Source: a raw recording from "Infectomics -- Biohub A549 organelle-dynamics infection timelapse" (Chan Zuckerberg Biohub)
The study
The archive films live A549 human lung adenocarcinoma cells carrying fluorescent organelle reporters, in 3D over time on a combined label-free and light-sheet microscope (Mantis), either uninfected or infected with Zika or Dengue virus. With this marker there are 8 uninfected and 8 Zika fields.

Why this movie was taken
It is one field of that collection, made to follow organelle dynamics during infection; it was not chosen for any event. Zika virus was added at MOI 5. Top panel: fluorescence, green = G3BP1, a cytosolic protein that gathers in stress granules. A viral sensor (magenta) is listed, but this well shows only background there, so no channel reports which cells are infected. Bottom panel: label-free phase of the same field, one plane. 100 frames, 10 min apart, from about 15 h to 31.5 h after infection; 0.189 µm per pixel. Fluorescence is a projection that may not span the full cell depth, shown with gamma 0.7; the brightest parts can saturate. Bleaching, drift and focus are uncorrected, so blur or brightness changes may be technical. Infection onset is not filmed, and fields from one well may overlap.

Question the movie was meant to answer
Does the distribution of G3BP1 change in cells exposed to Zika virus over this period, in which cells and when, and does cell shape or condition in phase change too, compared with uninfected fields?

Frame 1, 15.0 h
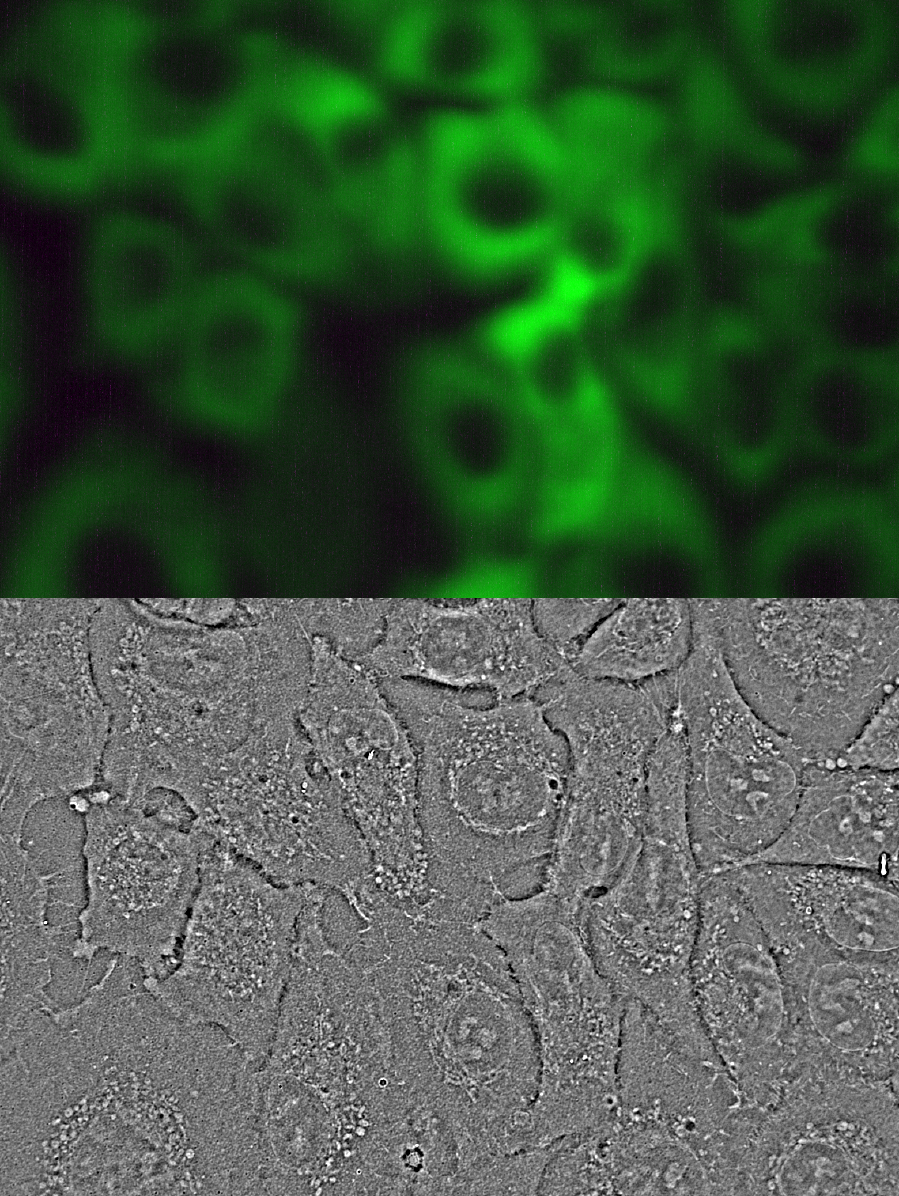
These A549 lung epithelial cells form a nearly continuous, flattened sheet and carry G3BP1, an RNA-binding protein that normally stays dissolved in the cytosol. When stress stalls translation, typically through eIF2α phosphorylation, mRNAs released from ribosomes bind G3BP1, and together they condense into stress granules. Zika replicates on remodelled ER membranes, and its double-stranded RNA can activate PKR, which would favour granules. In other work, however, Zika disrupted granules induced by arsenite, and its capsid and RNA bind G3BP1 (PMC6613768). The movie therefore asks whether exposed cells form granules, redistribute G3BP1 or deteriorate.

At 15 h, G3BP1 fills the cytoplasm and is largely excluded from nuclei, which appear as dark holes. The fluorescence is too blurred to resolve small granules, so their absence cannot be claimed. Cells differ in brightness, probably through reporter expression and cell thickness, so the intense patch between central neighbours is more likely thick or overlapping cytoplasm than a condensate.

In phase, the cells look viable, with spread lamellae, thin edge fibres, intact nuclei with prominent nucleoli, and vesicles and other organelles clustered around the nucleus. None is clearly rounding up or blebbing. Without a working viral sensor, this healthy look cannot tell infected cells from uninfected ones.

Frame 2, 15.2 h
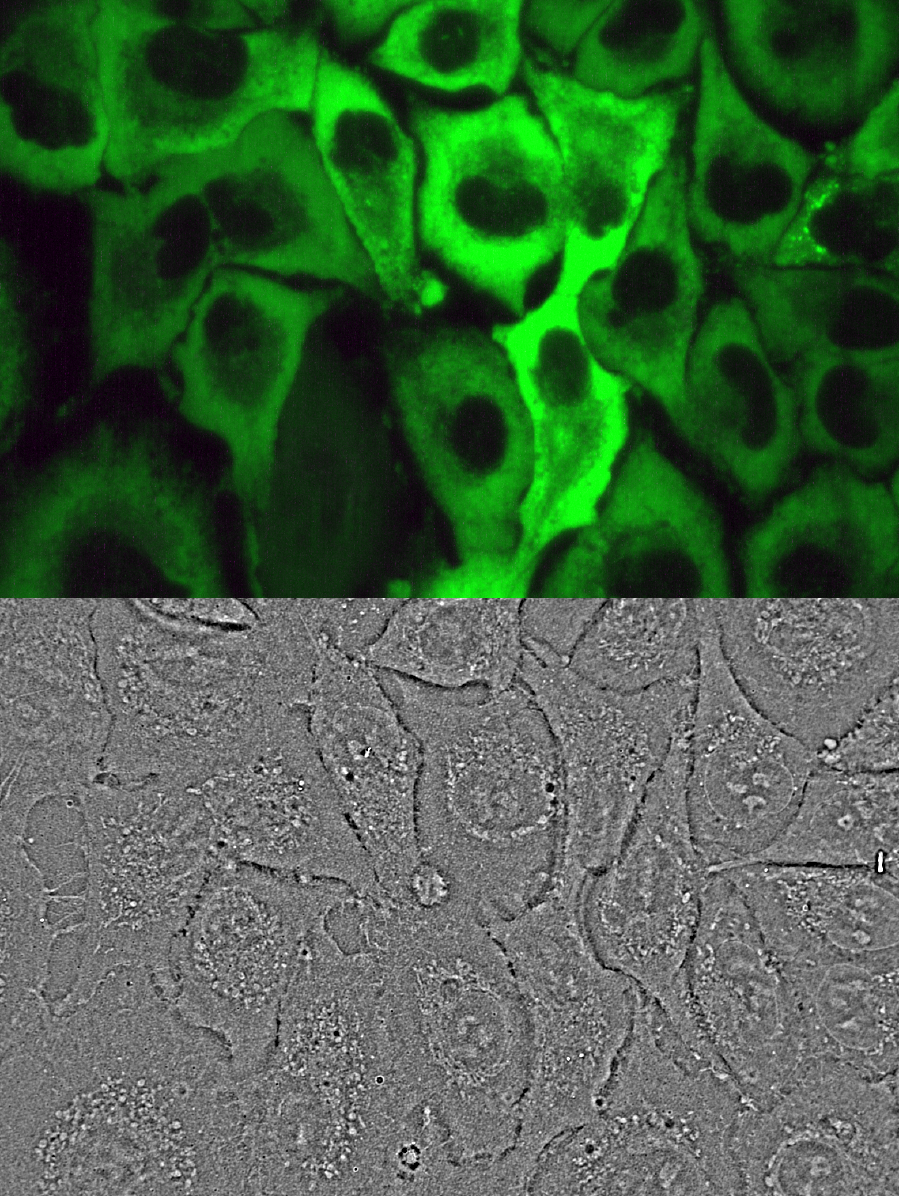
One cell near the right edge contains G3BP1 condensates: discrete bright puncta gather in the cytoplasm beside its nucleus, while almost all its neighbours keep the protein diffuse. These are probably stress granules, meaning translation may have stalled in that cell. Infection, PKR activation or unrelated stress could each be the cause. Their onset is unknown, because they become visible only as the fluorescence comes into focus.

Across the sheet, G3BP1 still fills the cytosol and spares nuclei. It is patchier around several nuclei, where phase shows crowded organelles that would displace cytosol. The intense central patch is now clearly smooth cytoplasm of strongly expressing, closely apposed cells, not a condensate.

The elongated cell above centre now has a rounded, G3BP1-containing body at its tapered tip, matched by a small sphere in phase. This is probably a bleb or a pinched-off retraction remnant, since its parent cell stays spread.

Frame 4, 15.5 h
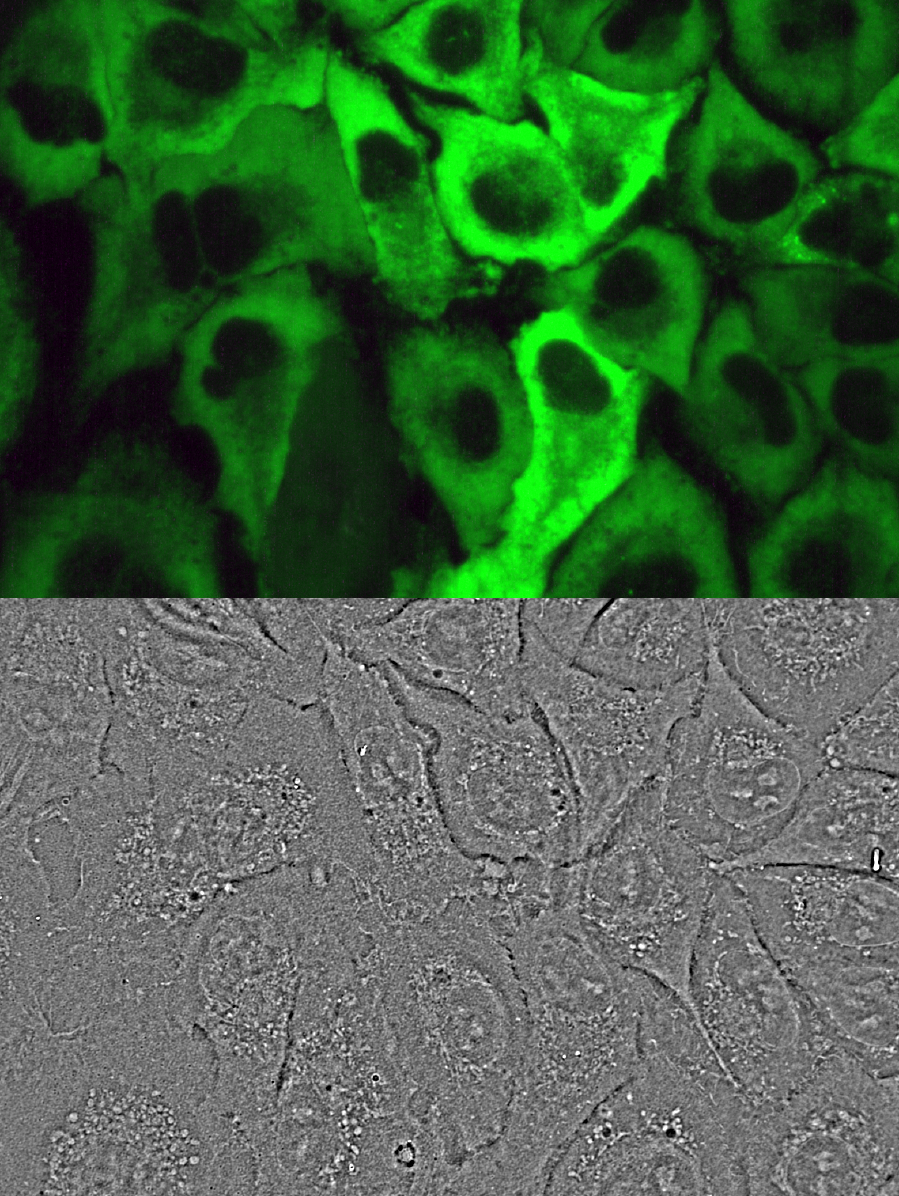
The sheet is moving and reshaping more than it is showing stress. The two strongly expressing central cells, joined by a broad neck of G3BP1-filled cytoplasm, have parted. The neck thinned within ten minutes and was gone by 15.5 h, with the upper cell drawing its tail back and the lower cell's end rounding off. Actomyosin contraction and loss of adhesion probably drove this. They could be sister cells or merely touching neighbours, and the adjacent cell now reaches into the gap.

The elongated cell's tapered tip has spread into a broad, blunt front, while the rounded body beside it broke into small fragments. That favours a shed remnant over a bleb and argues against a dying parent cell.

The granule-bearing cell at the right edge keeps its G3BP1 puncta, now spread more loosely around its nucleus and fainter, although focus could contribute. These condensates therefore last at least 20 minutes, and no other cell clearly joins it. Phase shows its neighbours still spread and intact.

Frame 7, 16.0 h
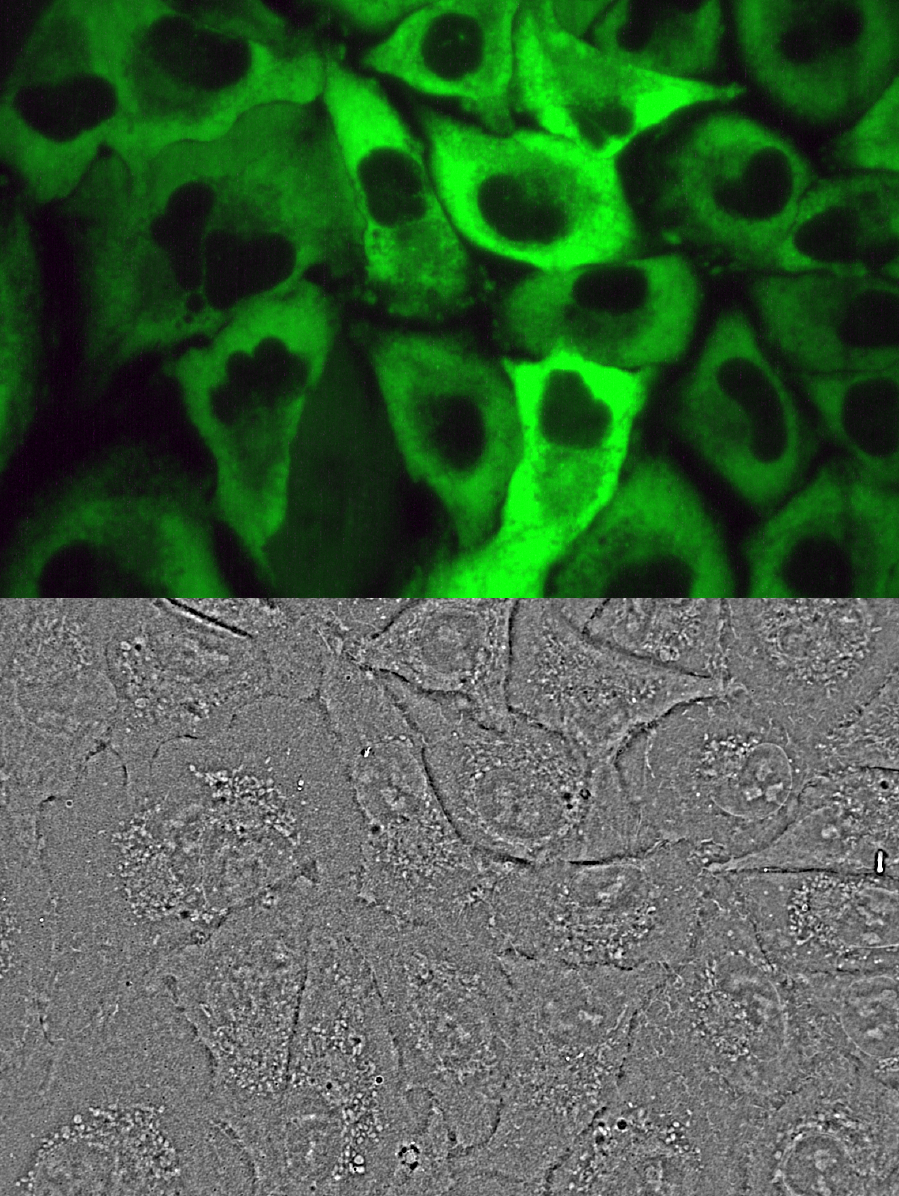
The granule-bearing cell at the right edge has probably dissolved its stress granules. Its G3BP1 puncta dwindle through 15.7 and 15.8 h and are gone by 16.0 h, leaving the protein diffuse. Nearby nuclear borders are still crisp, so defocus alone is an unlikely cause. Dissolution would fit relief of the translation block, with mRNAs returning to ribosomes. In other work, hepatitis C virus-infected cells cycle granules on and off as PKR and the eIF2α phosphatase cofactor GADD34 oppose each other, but nothing here shows that this cell is infected. No other cell forms clear granules.

The sheet keeps rearranging. The upper triangular cell withdraws its lower arm from its rounded neighbour, while the cell reaching into the gap pulls in its long tail and settles there.

Several G3BP1-free nuclear areas now look notched or lobed, including in the strongly expressing lower cell. Crowded perinuclear organelles could be indenting the nucleus or excluding cytosol beside it; a focus shift could also contribute. Phase shows no rounding or death.

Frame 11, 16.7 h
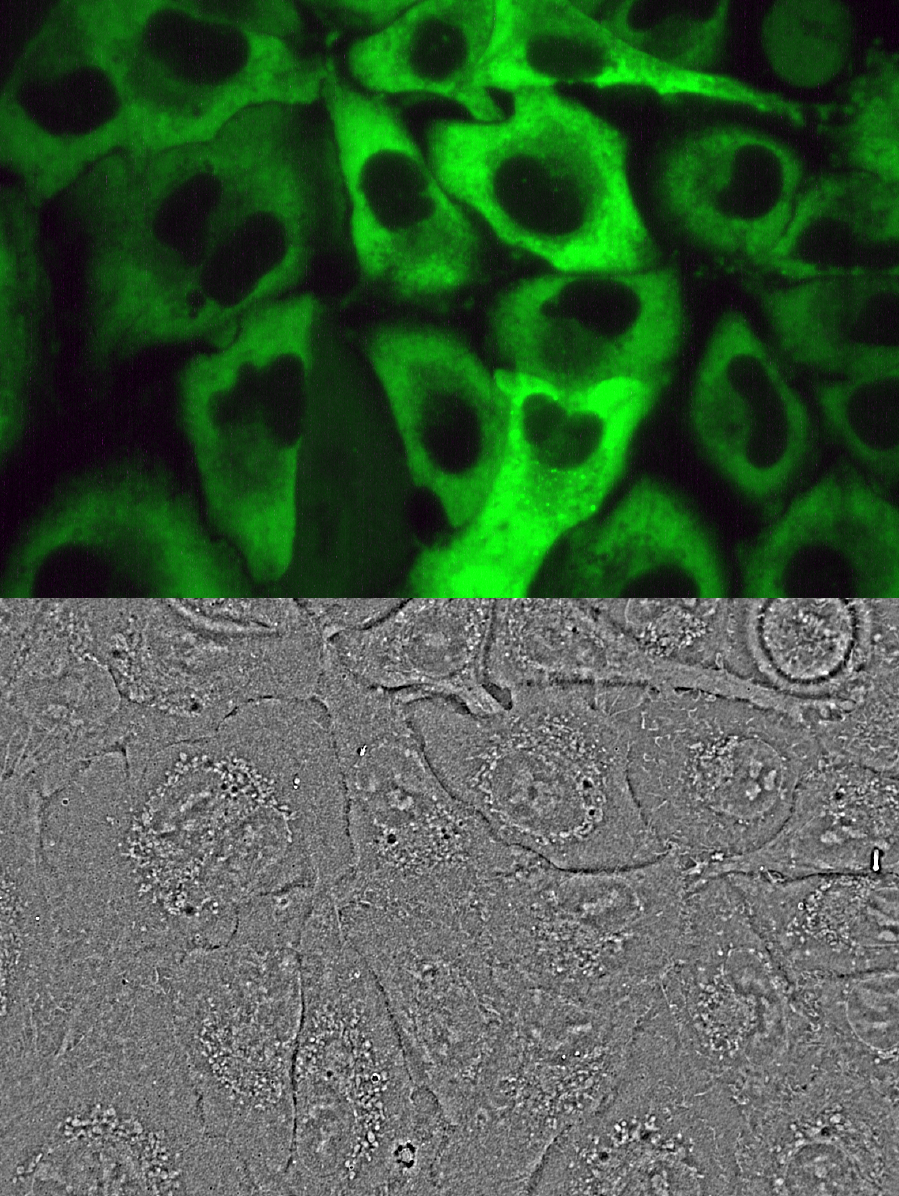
The strongly expressing lower cell abruptly condenses part of its G3BP1. No puncta stand out around its nucleus at 16.2 h, but by 16.3 h many small ones lie below and beside it, and by 16.7 h they persist, mostly smaller. These are probably stress granules: a translation block would release mRNA for G3BP1 to bind, and abundant G3BP1 lowers the threshold for assembly. Most of the protein stays diffuse, so the response is partial. Infection, reporter level or other stress could each be the trigger. The cell's nucleus also becomes deeply cleft, but the cell stays spread.

Near the upper right corner, a flat cell enters and proceeds through mitosis. It draws in by 16.3 h, leaving a fringe of retraction fibres, as its nuclear hole fills with G3BP1, as expected once the envelope breaks down. At 16.5 and 16.7 h it is a smooth sphere with an irregular G3BP1-poor bar inside, probably condensed chromosomes gathered at the spindle equator and excluding the protein. Exposure has therefore not stopped this cell from cycling, whether or not it is infected. Its triangular neighbour meanwhile stretches into a long, thin arm.

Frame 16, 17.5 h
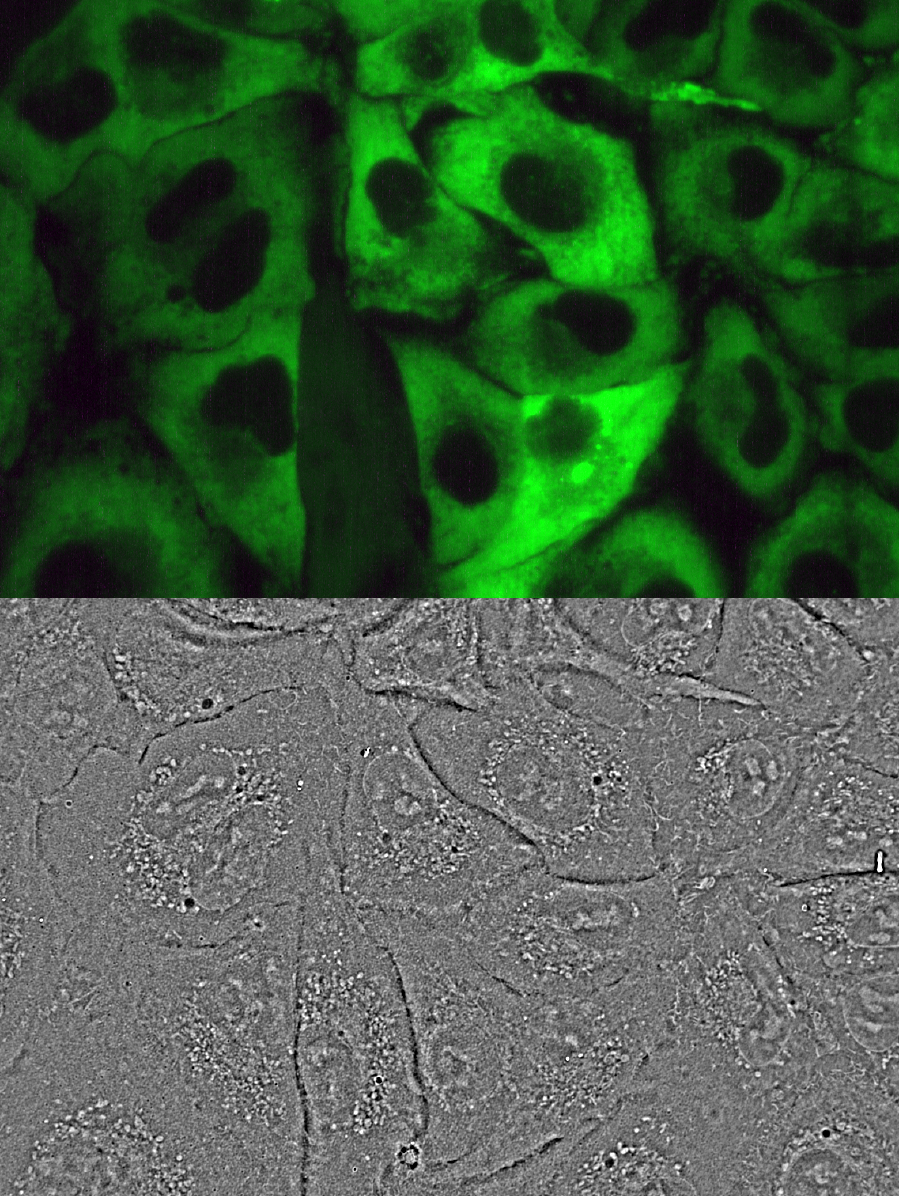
The strongly expressing lower cell is now coarsening its G3BP1 condensates. Its small puncta persist to 17.0 h, larger bodies appear among them by 17.2 h, and one body dominates by 17.3–17.5 h, with fewer small puncta left. This fits liquid-like granules fusing or growing at their neighbours' expense during continued stress, although high reporter expression could favour such a large assembly. Its nuclear region also becomes less dark, perhaps from cytoplasm lying over or under it; a leaky envelope is possible but unproven. Phase shows no rounding or blebbing.

The upper-right cell completes mitosis. At 16.8 h its sphere has become a smaller, blebbing body holding one compact G3BP1-free mass, probably a daughter's packed chromatin, with a second spreading cell beside it at the field edge. That mass enlarges into a full-sized G3BP1-free nucleus by 17.2–17.3 h as the daughter flattens, the course expected when an envelope reforms and the nucleus swells by import. The cleavage furrow itself falls between frames or outside the field.

Elsewhere G3BP1 stays diffuse. The triangular cell's long arm shrinks to a thin, bright remnant, and the elongated cell spreads its lower edge.

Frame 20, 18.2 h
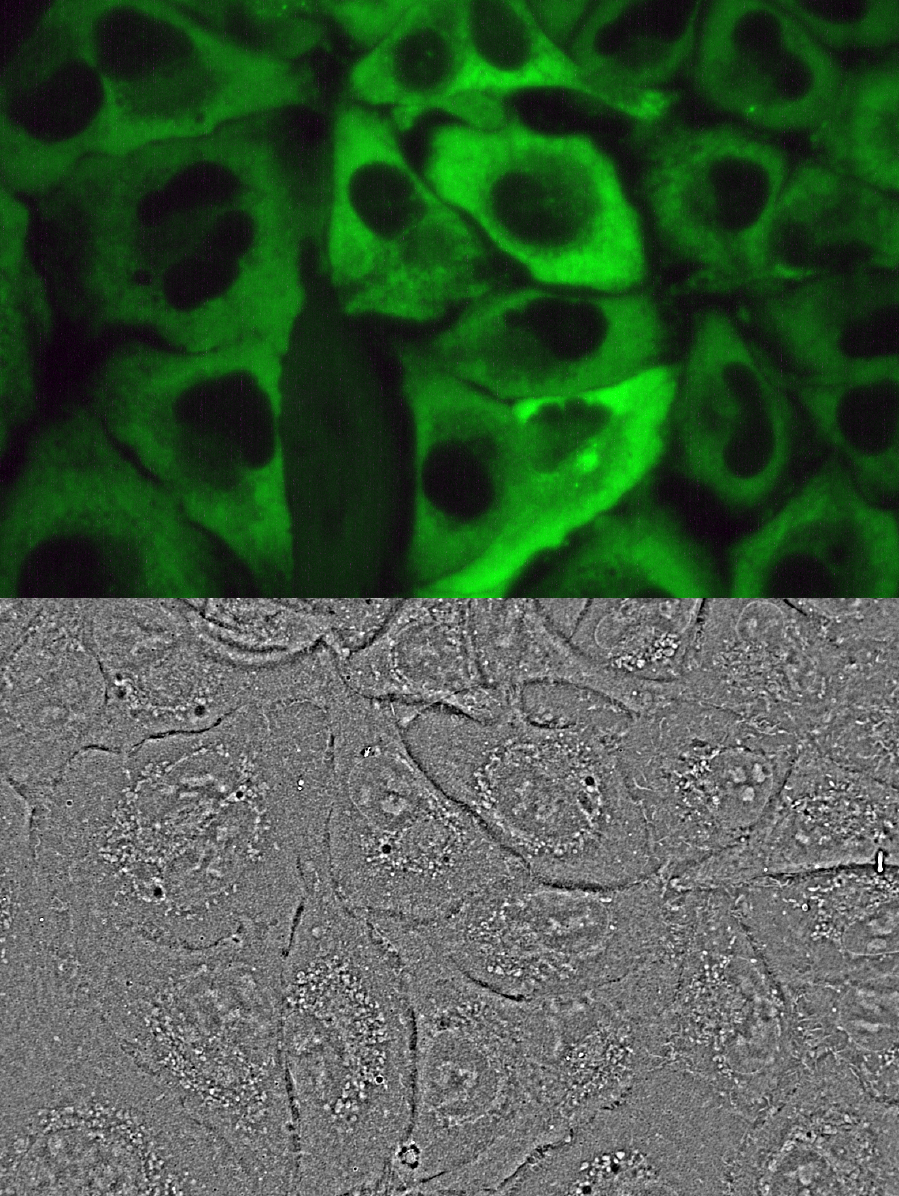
The strongly expressing lower cell is shrinking its G3BP1 condensate, though it has not cleared it. One large body with smaller satellites sits beside the nucleus from 17.7 to 18.0 h; by 18.2 h it is smaller and dimmer and few puncta remain. Some G3BP1 is probably returning to the diffuse pool, as expected if translation is recovering, but a body drifting out of focus would also look dimmer. The assembly has now lasted about two hours; the right-edge cell's granules cleared within an hour of first being resolved, but their onset was not filmed.

Around this body the cytoplasm also loses G3BP1 relative to the cell margins, and phase shows vesicles crowded there. Organelles probably displace cytosol and press on the increasingly scalloped nucleus. In other work, Zika replication compartments gather beside the nucleus, but ordinary Golgi and lysosome clustering could look similar, and notched or lobed nuclei are also common in uninfected fields filmed in the same experiment, so this shape is no sign of infection.

The triangular cell retracts its remnant arm to a short stub, and the bright cell above pulls in its lower corner and rounds its outline. Both stay attached; no other cell clearly forms granules.

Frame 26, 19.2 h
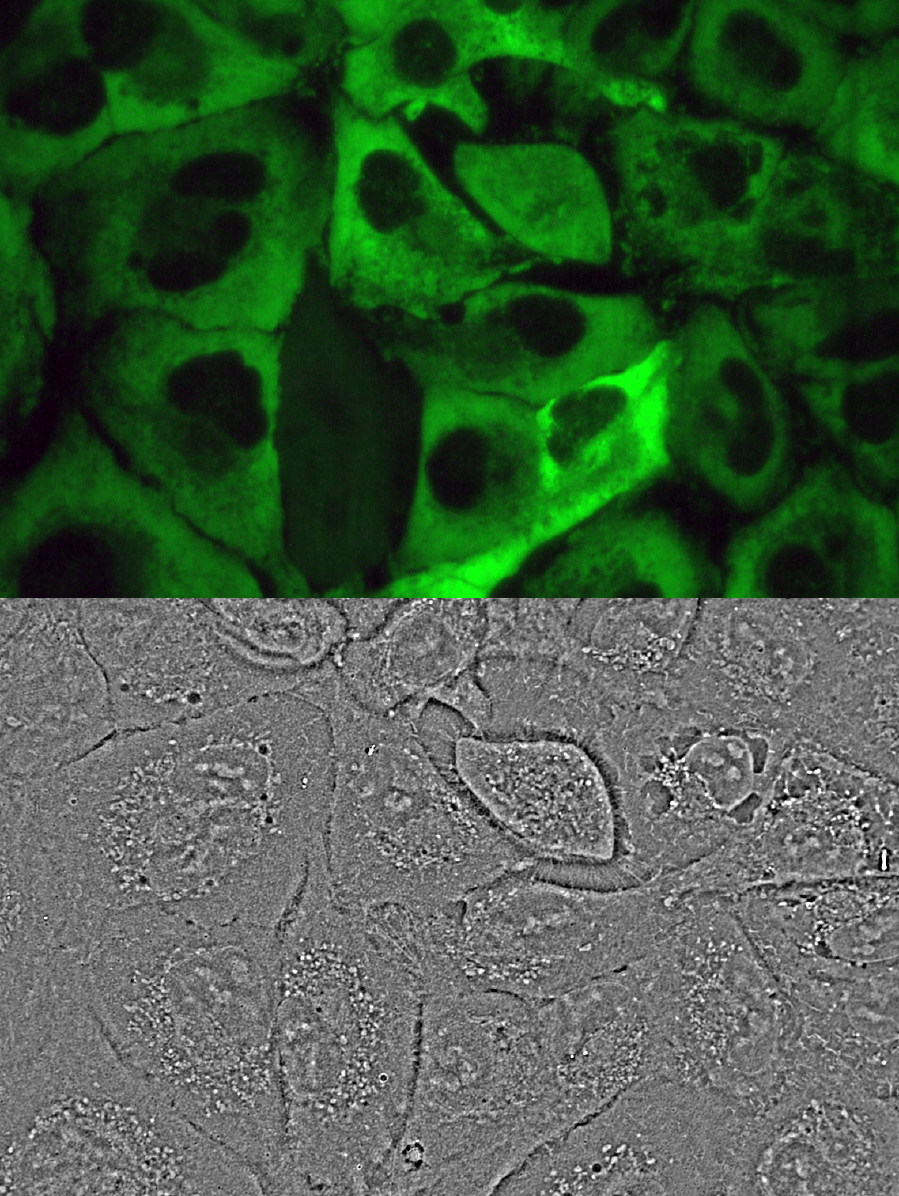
The bright upper cell has probably entered mitosis. Its G3BP1-free nucleus persists to 18.8 h, then fills by 19.0 h, as expected when envelope breakdown lets cytosolic protein mix throughout. By 19.2 h the cell has drawn into a smooth lens, its organelles dispersed and fine retraction fibres still anchoring it to the substrate. Its smooth outline argues against apoptosis, though chromosomes are not resolved.

The cell to its right is instead vacuolating. Phase shows compartments swelling around its nucleus from about 18.3 h, and by 19.2 h they are large G3BP1-free holes in dim, mottled cytoplasm. Its right-hand neighbour looks similarly disturbed. In other work Zika drives ER-derived vacuolation, but swollen endosomes or lysosomes remain possible, and infection is unconfirmed.

The strongly expressing lower cell loses its condensate by about 18.5 h, supporting dissolution. Its nuclear area later darkens and regains a crisp edge, which makes overlying cytoplasm likelier than a leaky envelope.

